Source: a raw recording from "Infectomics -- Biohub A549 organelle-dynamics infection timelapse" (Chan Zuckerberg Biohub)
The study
Live A549 human lung adenocarcinoma cells carrying a fluorescent organelle reporter were imaged in 3D over time on Mantis, a label-free and light-sheet fluorescence microscope. With this marker the record lists uninfected controls and dengue virus infection at MOI 5, 12 fields each.

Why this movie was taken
It is one of many fields in a systematic collection on organelle dynamics during infection, not chosen for what it shows. Dengue virus, MOI 5. Top: fluorescence, green = TOMM20 (mitochondria). A magenta viral sensor is listed, but this well shows only background there, so no channel reports which cells are infected. Bottom: label-free phase of the same field, one plane. 33 frames, 24.9 min apart, from 5 h to 18.3 h after infection (taking the archive's 'hours post perturbation' as the first frame); 0.168 µm per pixel. Fluorescence is a projection that may not span the whole cell depth, with gamma 0.7 and fixed contrast; the brightest parts can saturate. Bleaching, drift and focus are uncorrected. Fields of one well can overlap.

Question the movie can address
How, if at all, do mitochondrial shape, distribution and brightness, and cell appearance in phase, change over these hours, compared with uninfected fields?

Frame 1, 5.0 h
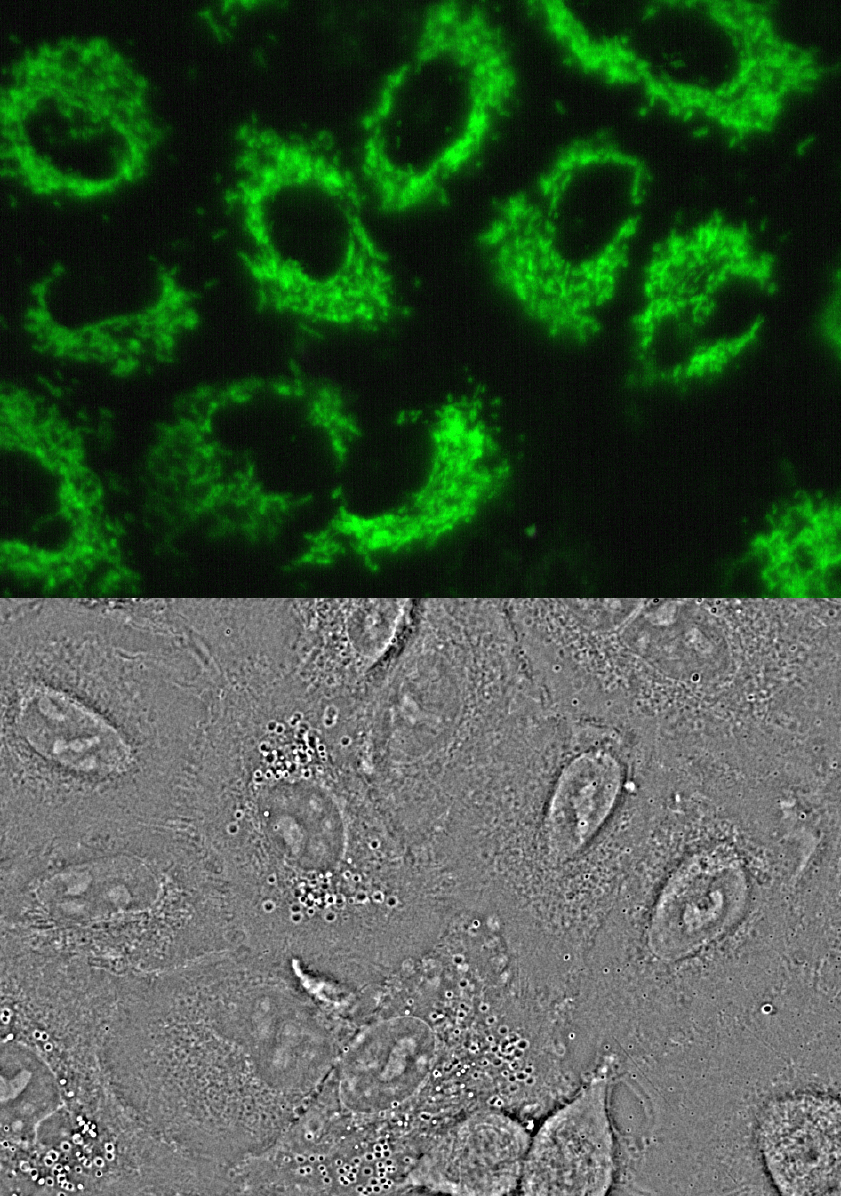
These A549 lung carcinoma cells carry a reporter on TOMM20, a receptor of the import complex in the mitochondrial outer membrane, so the signal maps where mitochondria lie. Mitochondria normally move along microtubules and are reshaped by fusion and DRP1-driven fission, tuning ATP supply and innate signalling through MAVS on the same membrane. Dengue virus enters by endocytosis and replicates on ER membranes, which contact mitochondria. In other studies it has elongated mitochondria by restraining DRP1, or fragmented them by cleaving mitofusins, so either outcome is plausible here.

At 5 h, early in a replication cycle, most cells look healthy: they are flat and spread, with smooth oval nuclei and distinct nucleoli in phase. Their mitochondria form a dense perinuclear mesh of short rods and tubules, encircling some nuclei and capping others on one side, with few at the thin periphery. Several cells hold clusters of round, refractile bodies, probably lipid droplets, though vacuoles or lamellar bodies are possible. Two compact cells at the lower edge show almost no TOMM20 signal, perhaps because they express little reporter or lie outside the imaged depth. Nothing here identifies infected cells, and this variety may simply be the A549 baseline.

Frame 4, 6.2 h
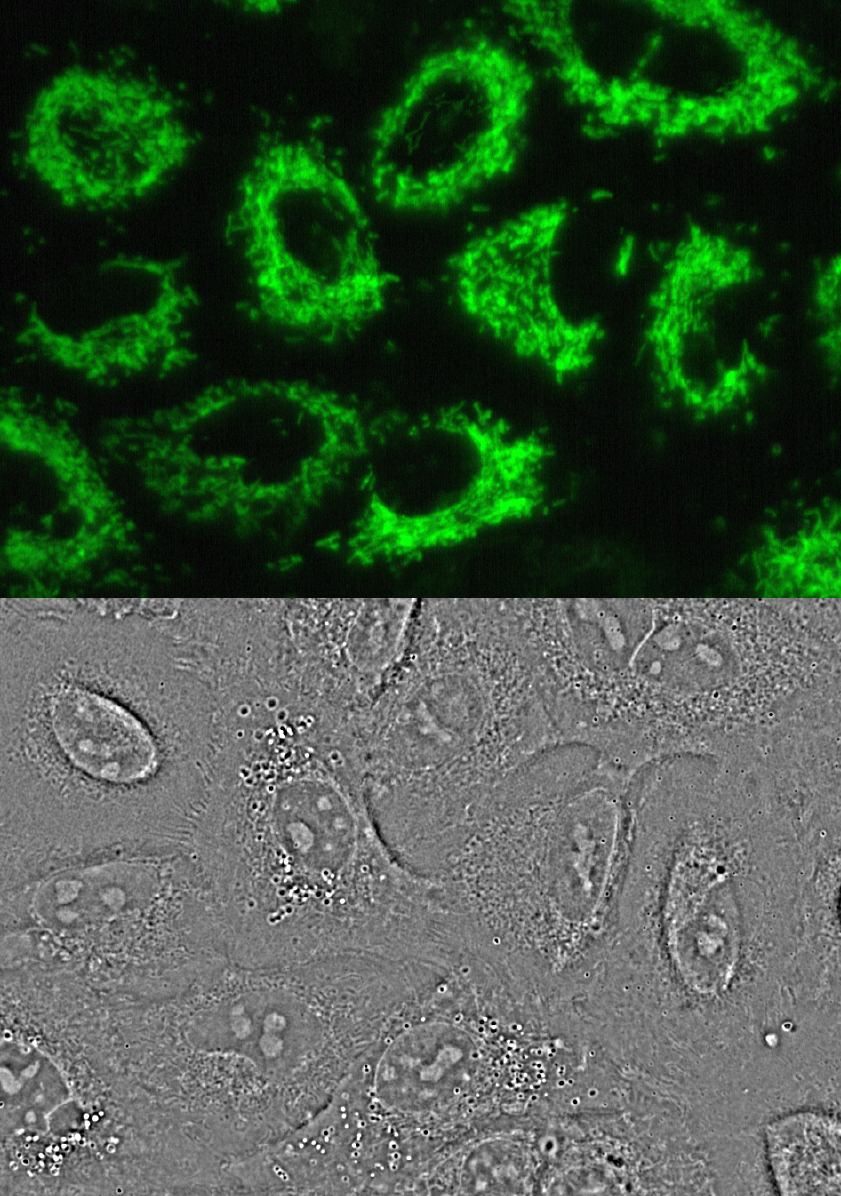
The cells spend this interval spreading and rearranging their contents, with no clear sign yet of viral damage. The two compact cells at the lower edge flatten from 5.4 h onward, exposing their nuclei and nucleoli. Their pairing suggests sisters re-adhering after a division before the movie. They remain almost without TOMM20 signal even when flat, which favours low reporter expression over the depth explanation I offered earlier.

In a right-of-centre cell, the nucleus narrows and ends up beside a curved cell border. Its mitochondria change from a ring to a crescent on the opposite side, leaving a few isolated rods beyond the nucleus. The ring opens, partly re-forms as a thin beaded chain at 5.8 h, then opens again, so this is probably nuclear repositioning and microtubule-based transport during crawling.

Mitochondria elsewhere remain short rods and tubules around nuclei; their sharper outlines after 5.0 h probably reflect better focus, not fragmentation.

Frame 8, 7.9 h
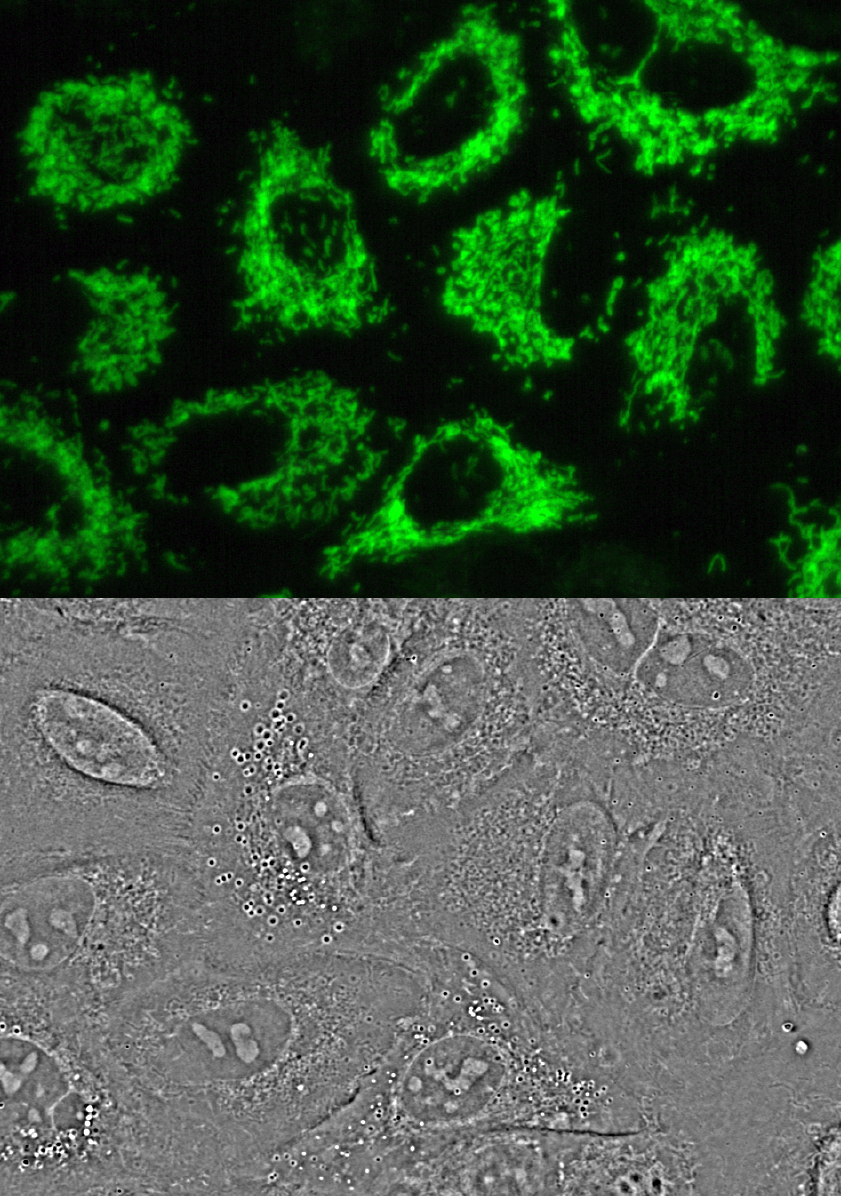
The cells keep repositioning nuclei and mitochondria relative to each other, and each does so in its own direction, which fits ordinary motility better than a synchronous viral effect. In the cell at the left edge, the nucleus shifts outward and the mitochondrial cradle beneath it becomes a cap on its opposite, inner side by 7.1 h. The cell at far right opens its ring at one nuclear pole by 7.1 h, leaving an arch; its nucleus loses its bright phase rim by 7.9 h, so that region is probably flattening. The lower central cell does the reverse, closing its crescent with thin strands. Microtubule motors and nuclear positioning probably drive these changes.

The crescent beside the curved border persists, with its stray rods still beyond the nucleus, so that polarity is stable over hours.

In the upper central cell, the refractile bodies spread from clusters at the two nuclear poles into a band along one flank of the nucleus. Their number does not fall, so the cell is moving them rather than consuming them. Mitochondria remain short rods and tubules, with no collapse or consistent fragmentation.

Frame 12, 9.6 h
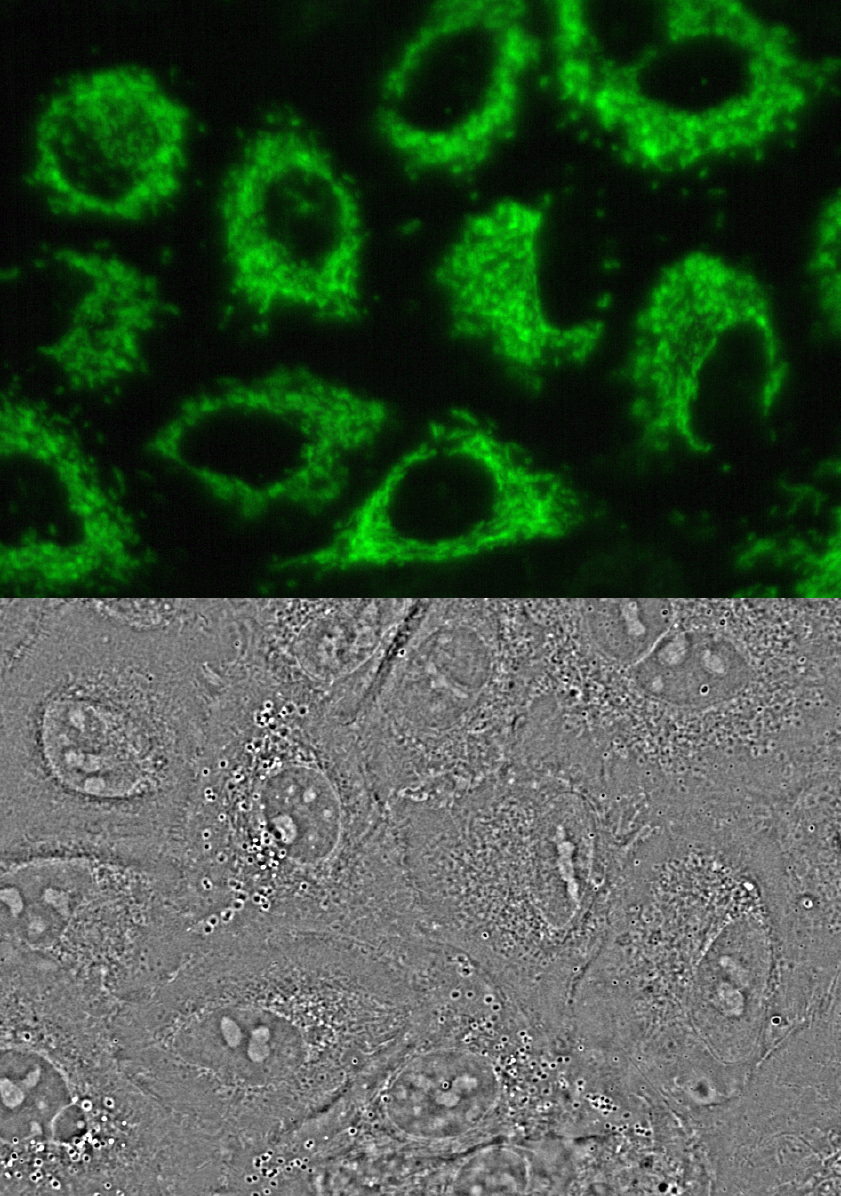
The cells continue to reshape the space around their nuclei, with no shared trend that would point to infection. In the upper-left cell the narrow, bright-rimmed nucleus broadens progressively and loses most of its rim by 9.6 h, so the cell is probably flattening there. The arched cell's nucleus also widens into a clear oval, supporting the flattening I inferred earlier, while its mitochondria keep their opening at the same nuclear pole. The left-edge cell's cap becomes concave, its arms reaching around the nucleus, and the cell left of lower centre closes its ring.

The crescent cell keeps its polarity, but its lower horn extends, retracts and extends again while the stray rods beyond the nucleus dwindle. This suggests local, reversible mitochondrial transport, although some rods may have left the imaged depth.

Mitochondria look thicker and more merged by 9.6 h, but focus softens across the field, so this cannot be read as fusion or swelling. Refractile bodies persist around the upper central nucleus.

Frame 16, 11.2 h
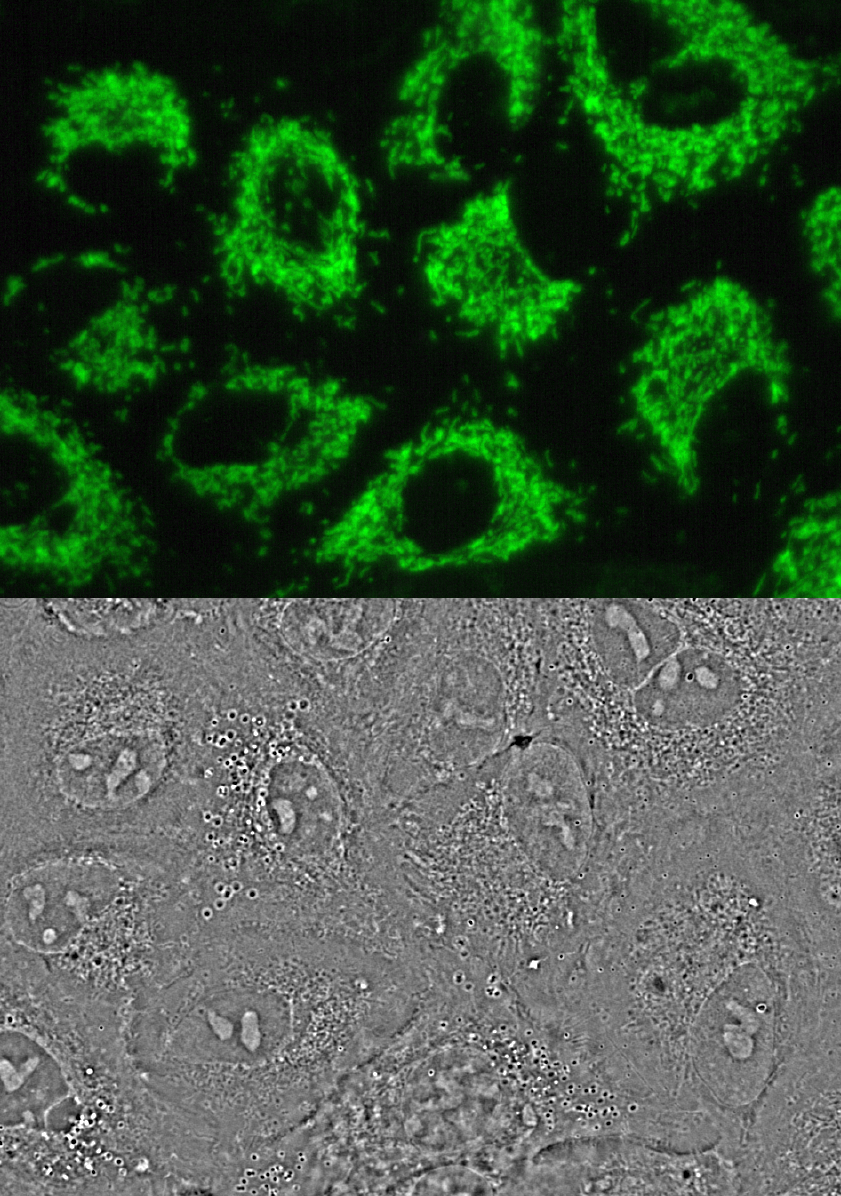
The cells keep moving nuclei and mitochondria past each other, and polarised caps become more common. In the upper-left cell, the mesh overlying the nucleus withdraws progressively to one side, leaving a cap by 11.2 h. The upper right-of-centre ring opens into an arch after 10.4 h. The left-edge cell does the opposite, as its nucleus moves inward and rods appear along its far side. Nuclear movement and microtubule transport probably drive these changes; infection could contribute, but nothing here shows it.

The crescent cell's nucleus broadens gradually, from about 12 µm across at 10.0 h to about 14 µm by 10.8–11.2 h, and its nucleoli change from one long string to a more open group. Slow flattening or rotation of the nucleus as the cell moves would explain this. Its horn shortens, but its polarity persists.

The lower central nucleus becomes obscured by coarse phase texture from 10.0 h while its mitochondrial ring stays intact. Local thickening or an overlapping neighbour is likelier than death.

Discrete short rods are clear again at 11.2 h, supporting focus blur rather than fusion or swelling at 9.6 h.

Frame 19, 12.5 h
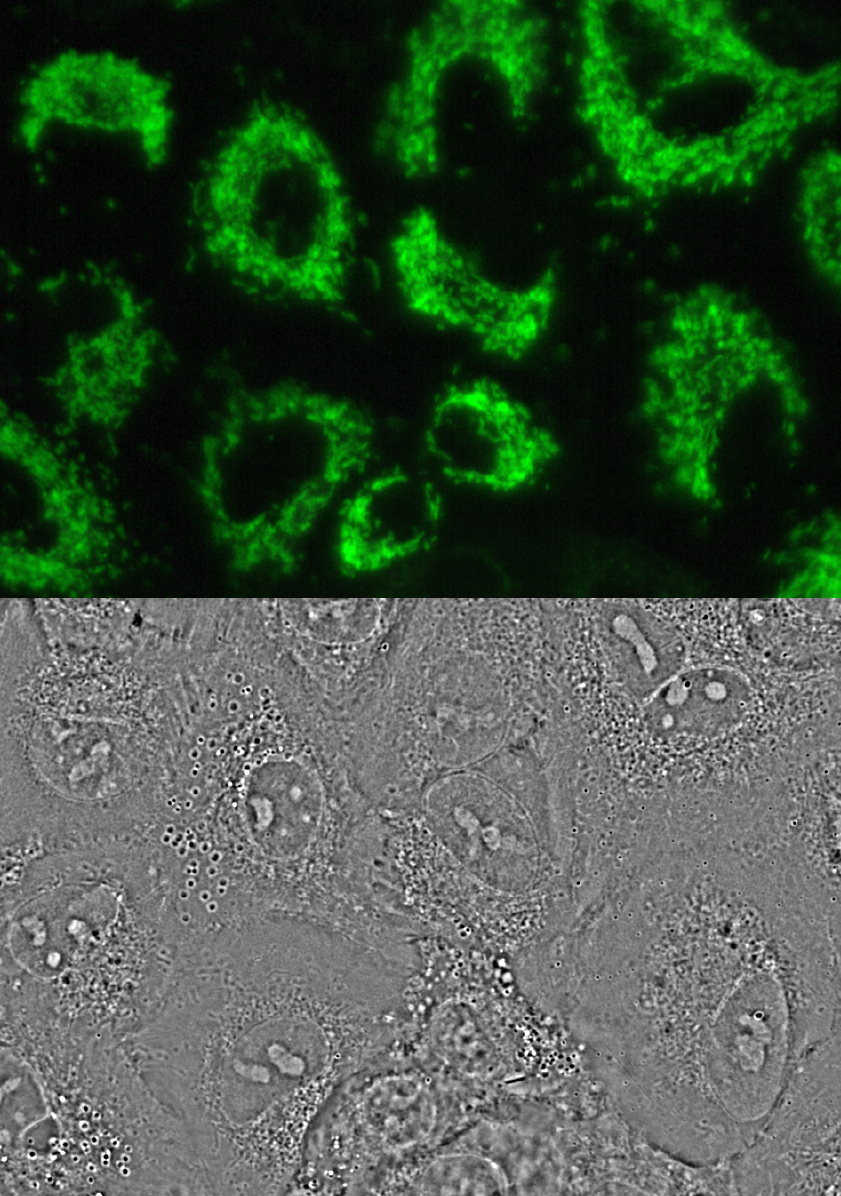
The lower central cell divides, showing that at least this cell completes mitosis and cytokinesis in the dengue-exposed well, though its own infection status is unknown. It rounds into a bright-rimmed oval by 11.7 h, and two daughters have separated by 12.1 h. Both are flattening at 12.5 h, with nuclear outlines visible. The coarse texture I attributed to local thickening or overlap from 10.0 h was therefore probably thickening before mitosis, perhaps with chromatin reorganisation.

Its mitochondria become sparse, separate short rods around a dark centre at 11.7 h. In other cells, mitotic CDK1 activates DRP1 to fragment the network, which helps partitioning. Both daughters inherit mitochondria, which look longer and more threadlike at 12.1 h, probably through renewed fusion, then gather into a ring or crescent around each nucleus. Rounding, however, also changes which depth is imaged.

The crescent cell's mitochondria thin into a curved band as its nucleus shifts within the concavity, continuing the ordinary repositioning seen earlier.

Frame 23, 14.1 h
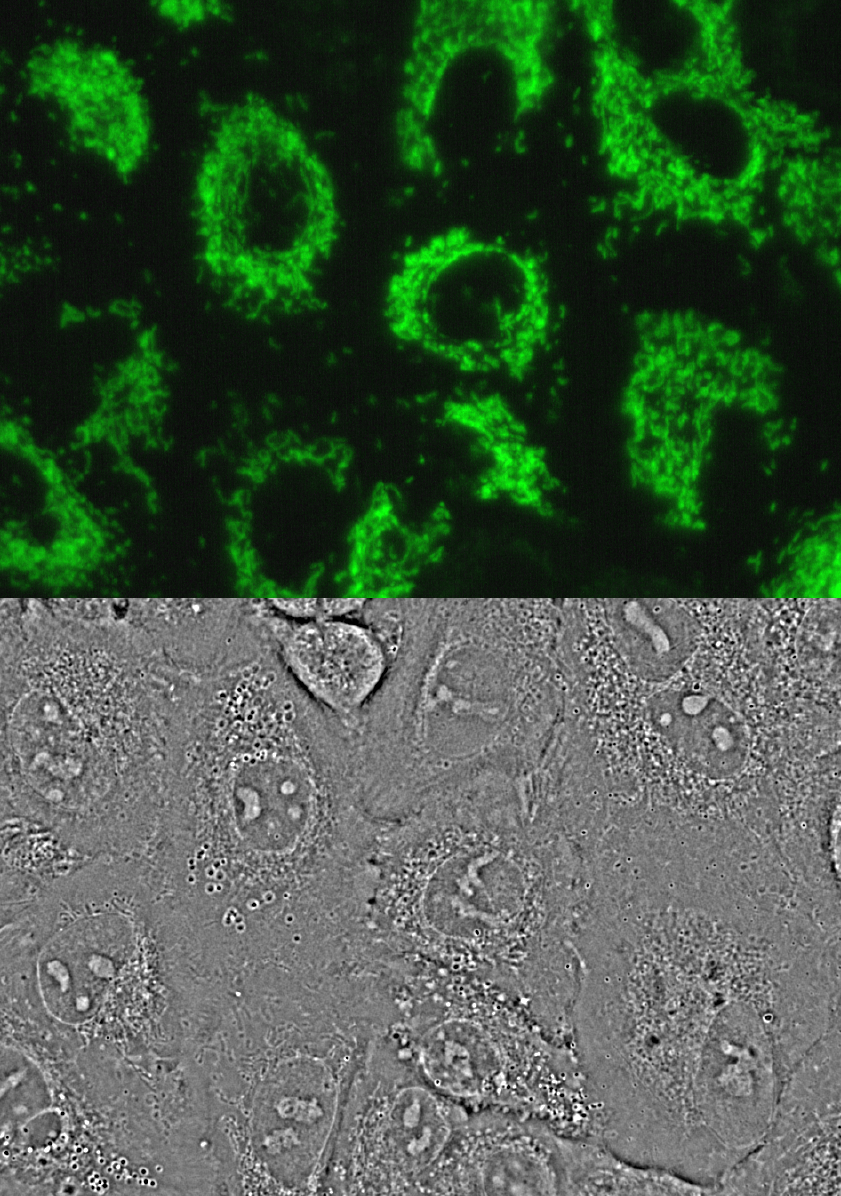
The crescent cell gives up the polarity it had held for hours, so that arrangement was long-lived but reversible. Its nucleus pushes toward its mitochondria, which first part into two lobes at 12.9 h, then form a U at 13.3 h. By 13.7 h thin threads lie across the nucleus and the arms nearly meet, and by 14.1 h a ring surrounds it. Nuclear movement probably displaces the mesh while microtubule transport carries mitochondria around the nucleus.

The daughters continue their return to interphase, spreading and regaining distinct nucleoli, as expected when ribosomal RNA synthesis resumes. Their mitochondria diverge: one daughter's ring opens and becomes a one-sided patch, whereas the other's crescent closes into a ring before becoming an irregular mesh.

At the upper edge, a cell with little TOMM20 signal rounds by 13.3 h and seems to show two apposed rounded bodies at 14.1 h. This is probably another division, though the edge cuts it off. No shared fragmentation or collapse points to infection.

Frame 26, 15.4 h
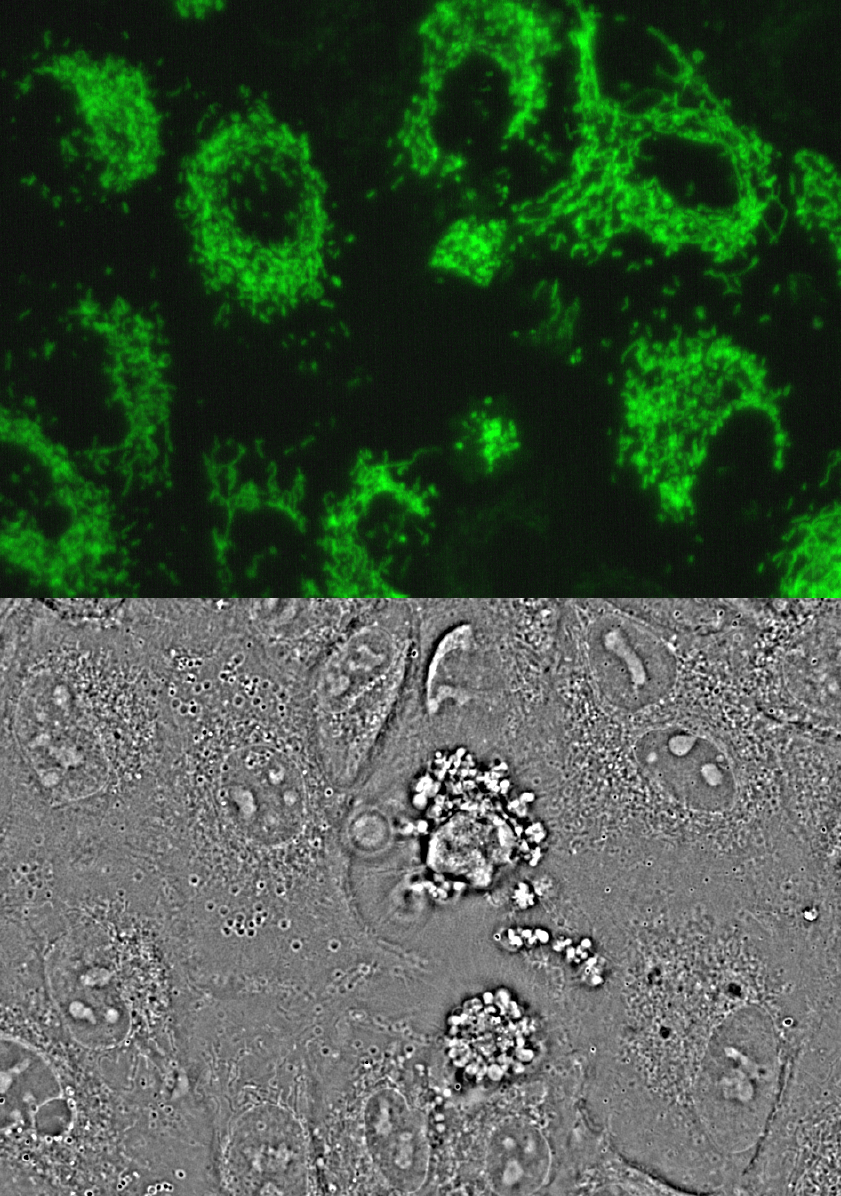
Two neighbouring cells are dying, the first clear deaths in this field, and their sudden shrinkage and blebbing look apoptotic. One is the former crescent cell, now ringed by mitochondria; the other, just below it, is the upper of the two daughters, still recognisable by its granule-rich cytoplasm. Both are still spread at 14.6 h and are retracted and covered in blebs by 15.0 h. In apoptosis elsewhere, caspase-activated ROCK drives actomyosin contraction that pulls cells in and forces out blebs. TOMM20 first outlines a jagged, thin ring in the upper cell, then both cells hold only compact clumps at 15.4 h, though rounding may carry some mitochondria out of depth.

Dengue infection activates caspase-3 in A549 cells (PMC4696832), and adjacency and timing might reflect shared infection, but this pair cannot separate that from chance. Light stress alone is less likely, because three uninfected fields imaged on the same schedule show no blebbing death in their readable frames.

The upper-right cell's mitochondria become long tubules reaching toward the vacated space by 15.4 h, probably as it spreads, although fusion could contribute. The cells at the upper edge flatten with visible nuclei, supporting division there.

